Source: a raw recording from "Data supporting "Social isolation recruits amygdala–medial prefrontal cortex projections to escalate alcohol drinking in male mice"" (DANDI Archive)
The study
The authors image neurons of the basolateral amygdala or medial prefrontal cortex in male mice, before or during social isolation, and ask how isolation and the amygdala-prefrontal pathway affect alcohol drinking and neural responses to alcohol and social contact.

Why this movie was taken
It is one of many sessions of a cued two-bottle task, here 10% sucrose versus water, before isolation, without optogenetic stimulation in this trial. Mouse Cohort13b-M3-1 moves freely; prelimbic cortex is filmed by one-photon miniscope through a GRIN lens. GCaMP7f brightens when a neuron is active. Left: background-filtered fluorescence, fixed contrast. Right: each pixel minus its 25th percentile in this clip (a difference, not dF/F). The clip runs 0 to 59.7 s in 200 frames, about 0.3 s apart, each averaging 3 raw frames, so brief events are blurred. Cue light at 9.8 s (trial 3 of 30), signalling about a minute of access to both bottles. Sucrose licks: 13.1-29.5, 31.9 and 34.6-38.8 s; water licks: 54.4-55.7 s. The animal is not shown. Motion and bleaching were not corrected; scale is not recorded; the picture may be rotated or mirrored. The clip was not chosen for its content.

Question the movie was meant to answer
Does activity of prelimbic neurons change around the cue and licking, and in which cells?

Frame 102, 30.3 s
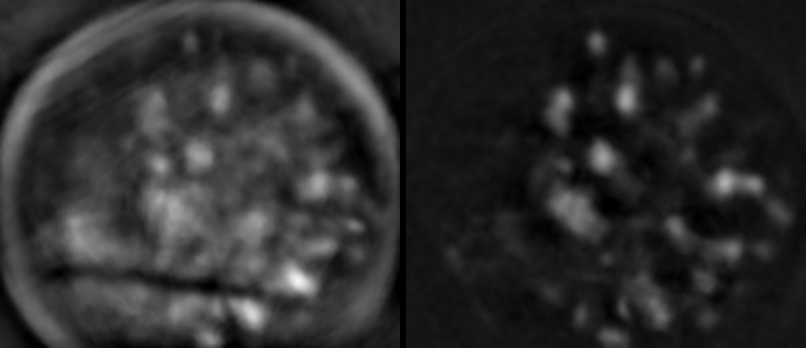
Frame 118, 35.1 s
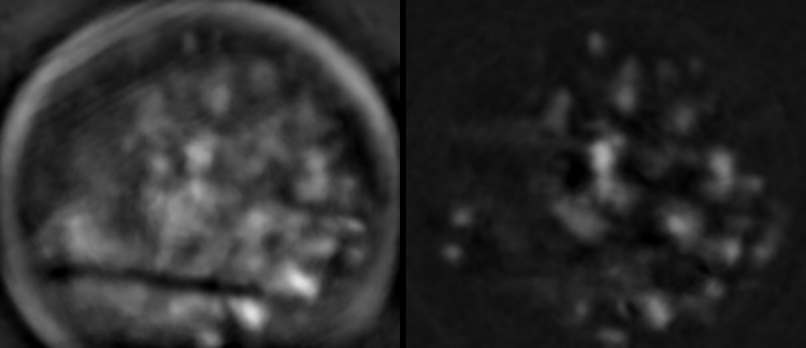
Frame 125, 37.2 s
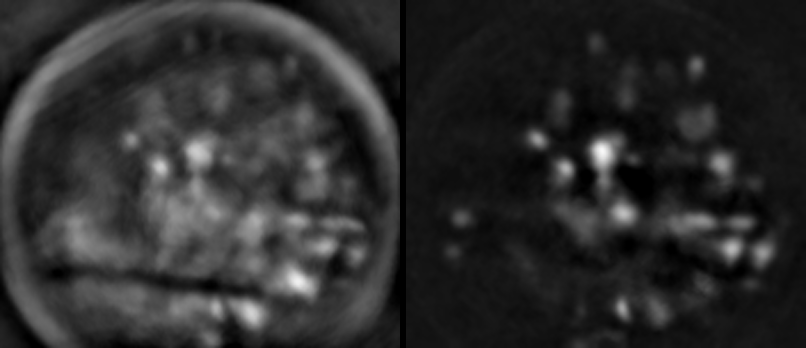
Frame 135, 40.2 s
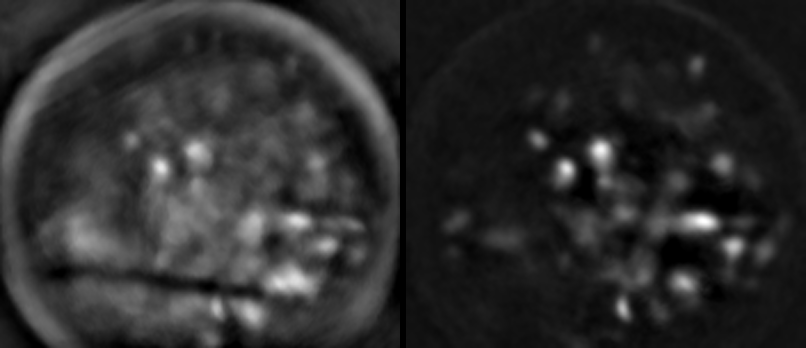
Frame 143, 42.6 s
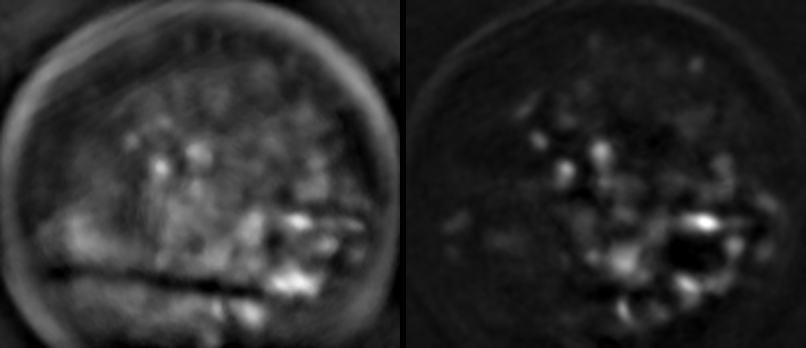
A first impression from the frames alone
Resuming sucrose recruits more prelimbic cells than starting it. The widest recruitment of the clip starts as licking resumes at 34.6 s, about 5 s after the long bout ended. The notes put it at twice the clip average over 3 s, against an unremarkable 1.5 times for the first bout. The sucrose is the same, so taste or tongue movement alone predicts similar responses. The extra recruitment may reflect a decision to return, an updated value, or a network primed by the earlier bout. The animal is unseen, and slight motion accompanies the restart.

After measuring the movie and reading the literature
No clear extra recruitment when sucrose drinking resumes
In one minute of recording, 13 of 84 prelimbic spots brightened as a mouse began drinking sucrose and 12 of 84 as it came back after a pause, so the reported extra recruitment on returning is not shown.

The decisive test, first starts against returns across all 30 trials with the animal's movement known, cannot be run on this excerpt. What follows compares one start with one return.

When the mouse went back to the sucrose bottle at 34.6 s, a set of prelimbic cells brightened together: 12 of 84 cell-like spots, against a clip average of 5.1. The image also shifted by about half a pixel, but the surge is the same with and without registration (1.94 and 2.00 times the clip mean). So the surge is real.

The reader said it was larger than the response to the first drink. Counting cells, 13 of 84 rose at the start and 12 at the return; the difference is -1%, with an interval from -13 to +11%. Nine relative thresholds agree to within one cell. Other measures lean the reader's way: three absolute thresholds give 15/16, 16/21 and 16/20, and rising pixel area favours the return in all six adaptive settings. None excludes equality: the area ratio is 1.15, interval 0.54-2.42. I had suspected brighter cells behind the pixel lean, but rise size does not differ (P=0.46), so its cause is open. Whether it is the widest event of the clip depends on the measure; a moment inside the first bout, 18.0 s, is about as wide.

Two of five other movies hold a long bout and a return. One has fewer cells at the return in three of four thresholds, though pixel area leans the other way in five of six settings. The other, a stimulated trial, has more at its second onset at every threshold (for example 5 against 1 of 47), but mostly fewer at its third. One of three resumptions is thus consistently larger.

No cell was shared between the two onsets with relative thresholds, but about two were expected (P=0.08), absolute thresholds restore two or three, and low overlap is common elsewhere at that lag.

Even the link to licking is moderate: P is 0.004 and 0.006 at the two onsets with relative thresholds, but 0.085-0.56 and 0.015-0.11 with absolute ones.

The source paper pools bouts at least 3 s apart. Bout-onset activity in rat prelimbic cortex is known, in about a quarter of neurons (PMC3622888). Only a start-versus-return contrast would be new, and it is not shown here.

I read this as ordinary onset recruitment of similar size twice, about 70% likely. That is a failure to show a difference, not proof of equality; decision, updated value and priming are untested.

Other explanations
1) Truly larger recruitment on return. For: restart pixel area up to 2.31x vs 1.78x; absolute-threshold ROI counts; rec_16131725 second onset. Against: 12 vs 13 of 84; rec_16131715 ROI counts in 3 of 4 thresholds; rec_16131725 third onset; that clip is a stimulation trial. Even if true, decision, value and priming are untested. About 0.12.
2) Spontaneous fluctuation or unseen movement coinciding with licking. For: peaks of similar relative size off onsets (18.0 s here; others in rec_16131729 and rec_16131719); onset P is 0.09-0.56 at the first onset with absolute thresholds. Against: P=0.004 and 0.006 at the two onsets with relative thresholds. About 0.13.
3) Motion or focus artefact. For: a shift of about 0.6 px at the restart. Against: unchanged by rigid registration; discrete spots decay over seconds. Axial movement not testable. About 0.05.
4) Separate cells for start and return (may coexist with the above). For: 0 shared of 14 and 13, expected 2.2. Against: P=0.08; 2-3 shared with absolute thresholds (P 0.19-0.38); low overlap elsewhere at the same lag. About 0.06.

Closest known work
Nearest, opened: PMC3622888, rat mPFC, mostly prelimbic, spike recordings: ~30% of neurons modulated by lick bouts, 25.3% at bout onset, 6.8% at offset; bouts coincident with first reward receipt were excluded. Same: recruitment at onsets of later bouts. Differs: rats, spikes, 200-ms windows, fluid reward after a choice; <10% modulated by the first lick alone, which is related but not a like-for-like start-versus-return test. Left as new: only a direct start-versus-return comparison, which this clip does not settle. PMC13633117 (source, opened): pooled bouts. Abstracts only: PMC4375994 (prelimbic inactivation and persistent sucrose licking), PMC13540613 (mPFC ensemble dynamics in a choice task).

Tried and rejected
Phase correlation failed on a library argument, replaced by windowed cross-correlation. Tested: registered versus unregistered, pixel thresholds with and without high-pass (10, 14), relative and absolute ROI thresholds (14, 20, 29), circular-shift nulls (11, 29), bootstraps over cells and tiles (20, 29), same-lag overlap (20). Rejected: my earlier reading that the second set is brighter cells (rise size P=0.46); disjoint ensembles. Corrected: rec_16131715 onset counts are 7 and 5, not 7 and 3. Not run: 30-trial test, locomotion covariate, axial motion, CNMF-E.
Data form: I used the left panel, not the baseline-subtracted right one, so the 25th-percentile subtraction cannot produce the result. One-photon depth overlap, the band-pass filter, 8-bit storage and 3-frame averaging can merge neighbours and distort both ROI counts and pixel area; a 60-s excerpt with one event of each type can by itself give an apparent ranking.

